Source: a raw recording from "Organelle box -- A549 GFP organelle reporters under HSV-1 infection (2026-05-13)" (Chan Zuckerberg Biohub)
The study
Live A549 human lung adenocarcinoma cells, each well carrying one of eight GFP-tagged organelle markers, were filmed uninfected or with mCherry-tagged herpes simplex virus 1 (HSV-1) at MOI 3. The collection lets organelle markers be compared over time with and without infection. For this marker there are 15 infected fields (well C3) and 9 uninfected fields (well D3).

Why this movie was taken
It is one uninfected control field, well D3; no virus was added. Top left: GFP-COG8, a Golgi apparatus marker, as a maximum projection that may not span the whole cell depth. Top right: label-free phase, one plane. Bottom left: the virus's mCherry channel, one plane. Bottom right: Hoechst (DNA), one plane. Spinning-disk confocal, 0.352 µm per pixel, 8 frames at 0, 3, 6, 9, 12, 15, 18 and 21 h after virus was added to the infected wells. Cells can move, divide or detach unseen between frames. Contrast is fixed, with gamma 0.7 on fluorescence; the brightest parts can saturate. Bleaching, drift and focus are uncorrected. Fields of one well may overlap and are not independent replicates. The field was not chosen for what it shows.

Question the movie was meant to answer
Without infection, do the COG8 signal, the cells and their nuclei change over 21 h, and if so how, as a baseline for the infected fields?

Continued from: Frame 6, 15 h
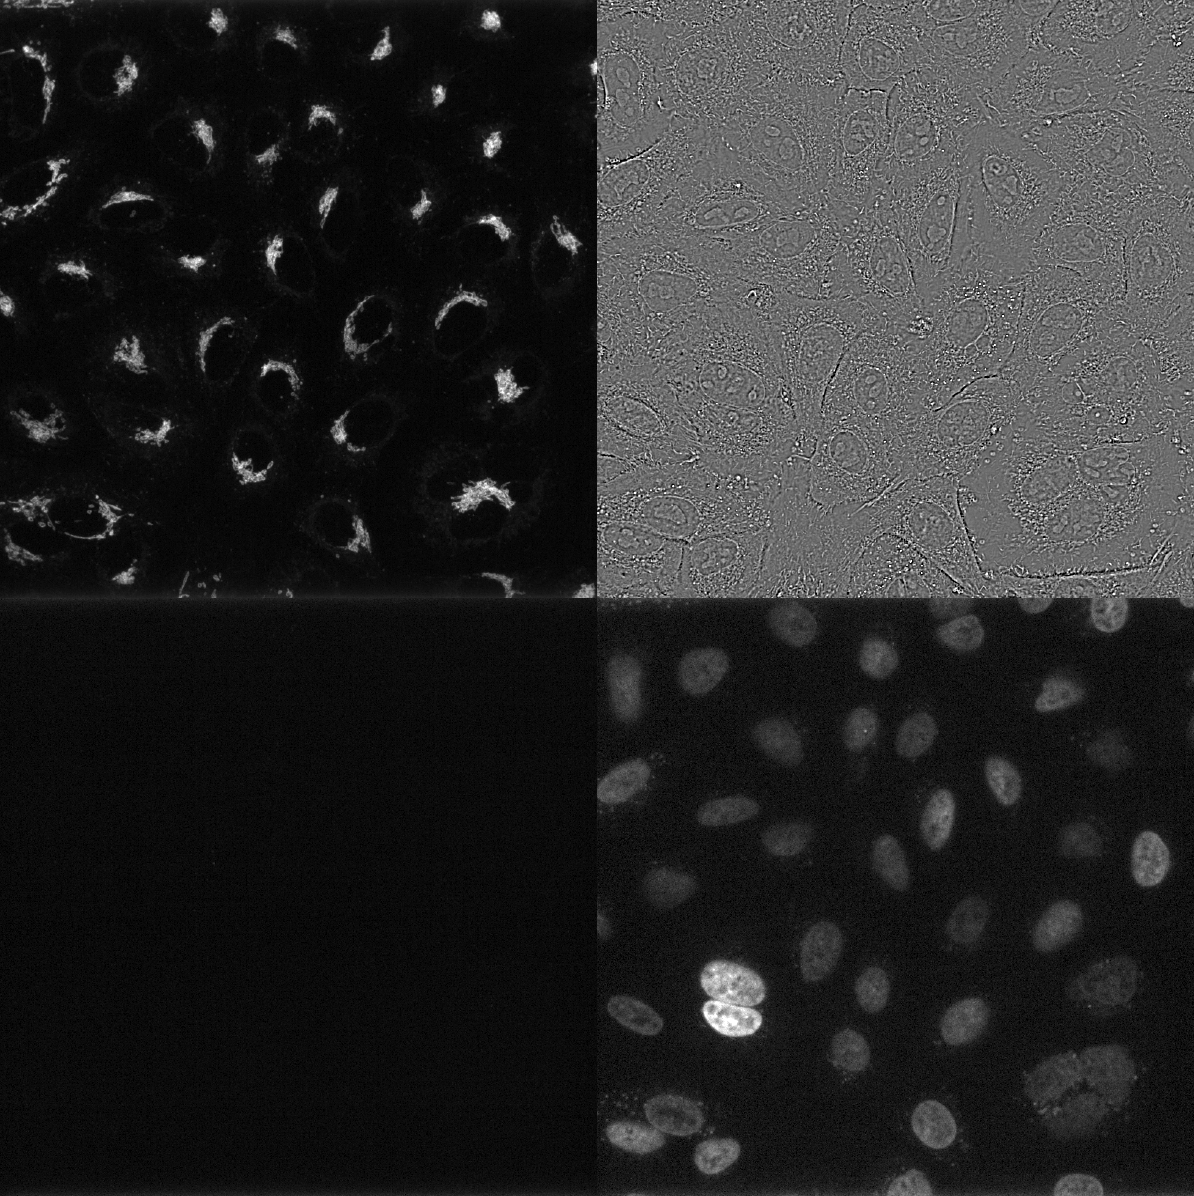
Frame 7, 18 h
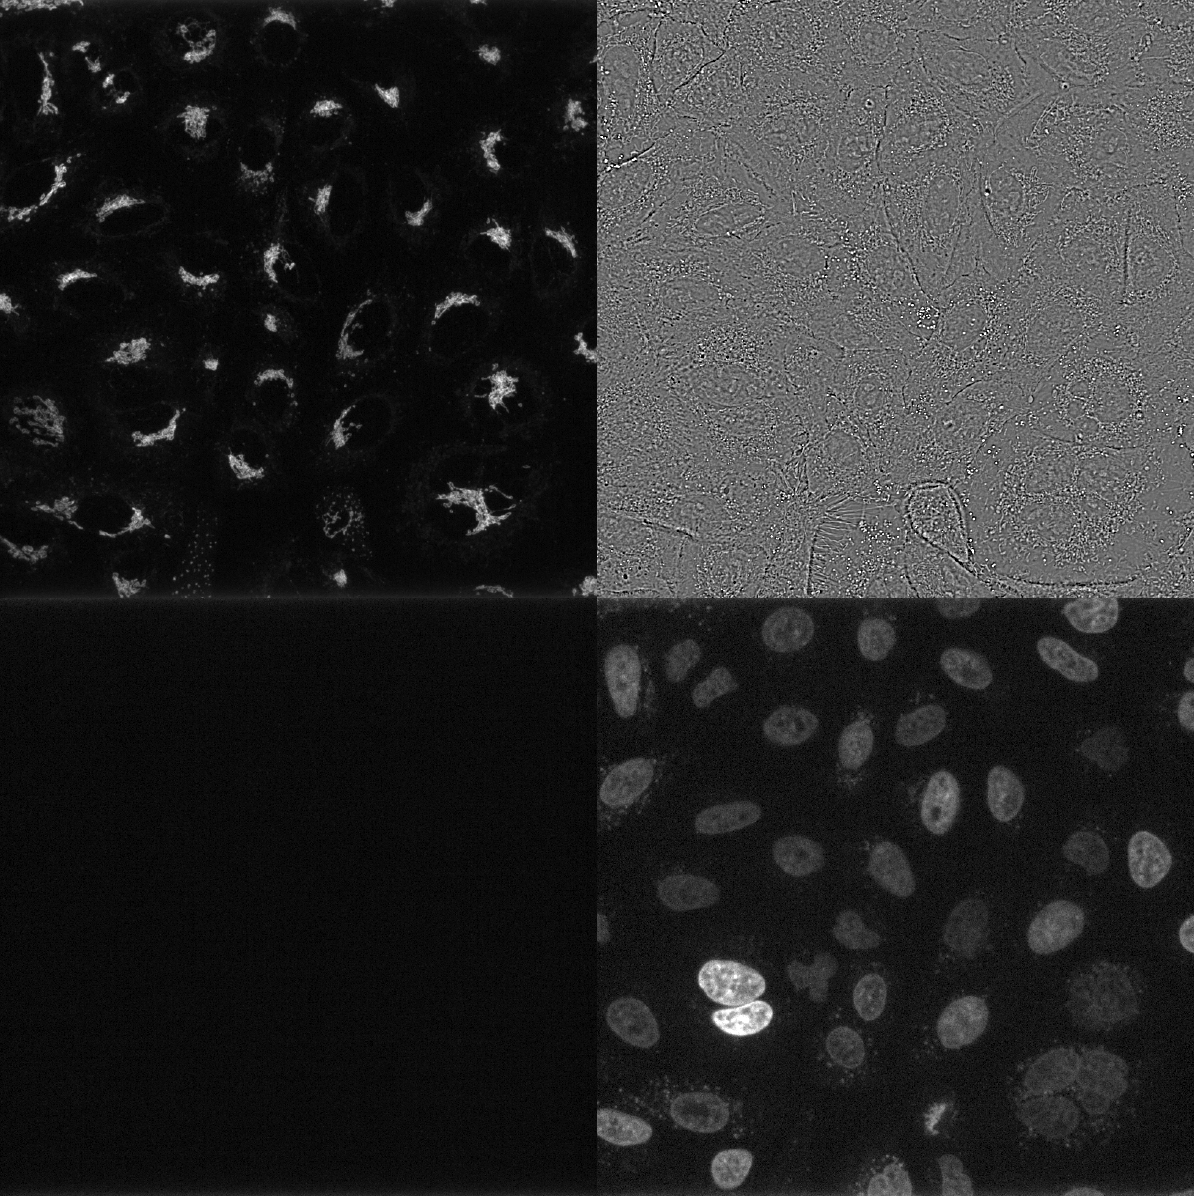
The uninfected cells resume visible mitosis after the 15 h lull, again dispersing the Golgi and regathering it in daughters. Right of the bright pair, a smooth oval nucleus with a COG8 crescent is replaced by two small, lobed nuclei, each beside a small, dense patch. A similar replacement occurs near the upper left margin, with looser patches. Both pairs are probably daughters in early G1, their envelopes still irregular, so these cells began and finished mitosis within 3 h.

Toward the lower edge, a cell whose COG8 lay in a patch at one side of its nucleus has rounded up. Its Hoechst forms a narrow bar, fitting an edge-on metaphase plate or late prometaphase, and its COG8 is broken into short strands partly ringing the DNA, with scattered specks. None of these three cells had COG8 ringing the nucleus at 15 h, so a ring is not an obligatory prelude visible 3 h ahead. The flat cell beside it has pulled back its margin on retraction fibres and its COG8 is scattered puncta. It is probably rounding for mitosis too, but no nucleus lies in this plane to show its stage.

Near the left margin, COG8 has loosened into a network over an oval interphase nucleus, possibly in G2. The lobed clusters stay misshapen on either side of a visible boundary, and both their Golgi are more branched. Sharper nuclear texture and specks may reflect focus. mCherry remains empty.

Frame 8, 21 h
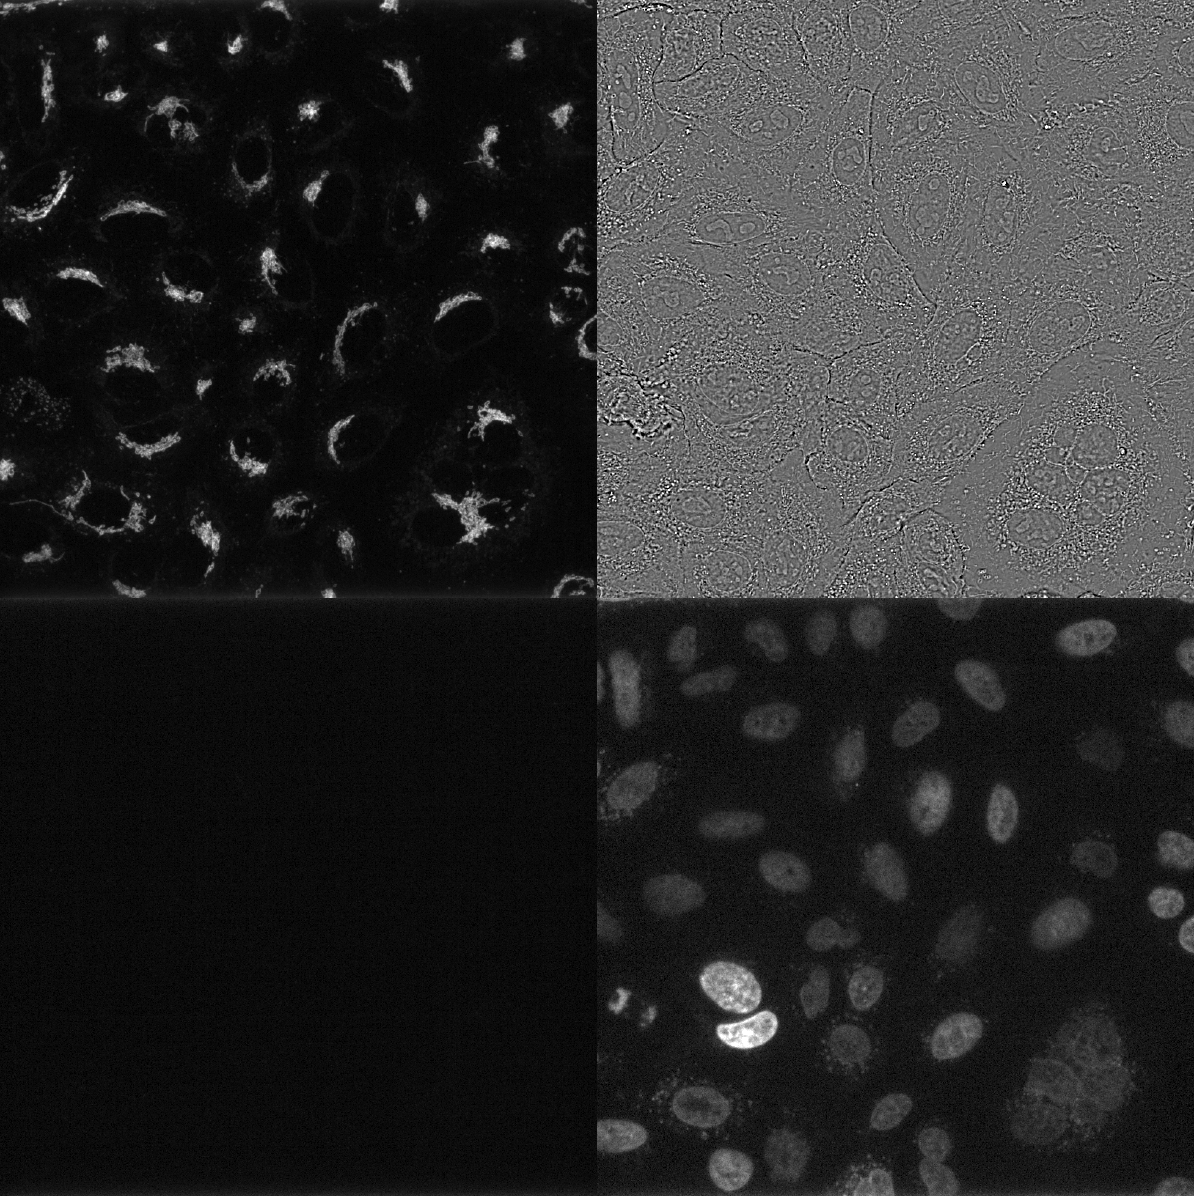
Uninfected division continues to the end, and the left-margin cell supports its suggested G2 state: its loosened COG8 network is now faint puncta, and its DNA has parted into two condensed masses, fitting anaphase or early telophase. At the upper edge, a ring-like COG8 pattern around one nucleus gives way to two smaller nuclei with separate compact patches, probably daughters. At the right margin, a large oval nucleus with a one-sided COG8 crescent is replaced by two small round nuclei, each with COG8 in separate arcs, probably daughters whose ribbons have not yet joined up. The lower-edge metaphase cell has likewise probably divided, with two small nuclei and COG8 regathered beside each. The lobed daughters right of the bright pair keep compact patches, one nucleus still constricted.

The boundary that separated the two abnormal cells at 18 h is no longer visible, and their nuclei now crowd together in what looks like one large cell outline holding two branched Golgi. The cells may have fused, or an incomplete cytokinesis may have regressed; overlap is also possible. The bright pair persists, its lower nucleus indented.

With mCherry still empty, this field's baseline is reversible mitotic Golgi dispersal plus variable interphase shape, including rings and loosened networks. Dispersed COG8 therefore points to HSV-1 only in cells shown to be in interphase, and only beyond this normal range.

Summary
Uninfected A549 cells kept cycling for 21 h, and their Golgi was dismantled and rebuilt as they divided. GFP-COG8 marks ribbons that, from other work, are unlinked in G2, broken into clusters by CDK1 in mitosis and reassembled from telophase (PMC10941482). At 0 h most interphase cells held a compact or crescent-shaped ribbon, and one had a ring around granular DNA. By 3 h two smaller nuclei with separate Golgi had replaced it. Mitotic cells at 3, 9, 12, 18 and 21 h had COG8 as haze, specks or broken strands. Where daughters could be identified, COG8 had regathered by the next frame, usually as compact patches. At 15 h no cell was visibly in mitosis, and several compact Golgi had lengthened into crescents, probably as daughters moved through G1. The sheet closed its open gaps by 9 h, partly by a cell spreading a thin lamella. One abnormal cell, probably multinucleate, rounded up around 3 h and left two cells with misshapen nuclear clusters; the boundary between them, visible from 6 to 18 h, was gone at 21 h.

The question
Partly answered. COG8 did change without infection, but reversibly: it dispersed in mitosis (3, 9, 12, 18, 21 h), regathered in probable daughters (3, 6, 12, 18, 21 h), and varied between patch, crescent, ring and network in interphase. Ribbons remained in most interphase cells at 21 h. Mean COG8 brightness within the Golgi fell slowly, by about 28% here and by about 19% and 25% in two other control fields, while the labelled area stayed about the same. Bleaching, focus or less marker per cell could each explain that, and early saturation makes it an underestimate. In one infected field the labelled area instead fell more than tenfold. Nuclei in the field rose from roughly 30 to roughly 50, through division and perhaps migration. Most nuclei stayed smooth ovals; the lobed clusters and some new daughters were exceptions. mCherry stayed empty. Three fields of one well with 3 h gaps cannot give division rates or independent replication.

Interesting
First, several cells had extended or ring-like COG8 one frame before mitosis or probable daughters appeared (0–3, 3–6, 6–9, 18–21 h). In 15 such cells COG8 spanned a median of 180° around the nucleus, against 110° in the rest, and at least 200° in 7 of 15 against about one in six. This could reflect G2 ribbon unlinking, but none of three dividing cells had a ring before 18 h, and pre-division nuclei are also larger. Confidence is moderate; a FUCCI or PCNA reporter filmed every 10 minutes, with Golgi FRAP for connectivity, would test it.

Second, the abnormal cell's two daughters rebuilt their Golgi beside lobed nuclei, first as compact patches at 6 h, then as branched networks by 18–21 h, before apparently coming to share one outline. Multipolar mitosis followed by regression of an incomplete cytokinesis could explain this, as could fusion or overlap. Abnormal nuclei are clear, but their origin is uncertain; faster 3D imaging with membrane, centrosome and tubulin markers would separate these.

Third, Hoechst-positive specks around nuclei increase from about 9 h, roughly eightfold in count by 21 h here, more than the rise in nuclei, and also increase in two other control fields. They could be dye in lysosomes, mitochondrial DNA, cytosolic DNA or mycoplasma. The rise is fairly secure, though focus makes counts jump between frames; the identity is unknown. LysoTracker, mitochondrial and DNA co-staining, unstained controls and mycoplasma PCR would distinguish them.

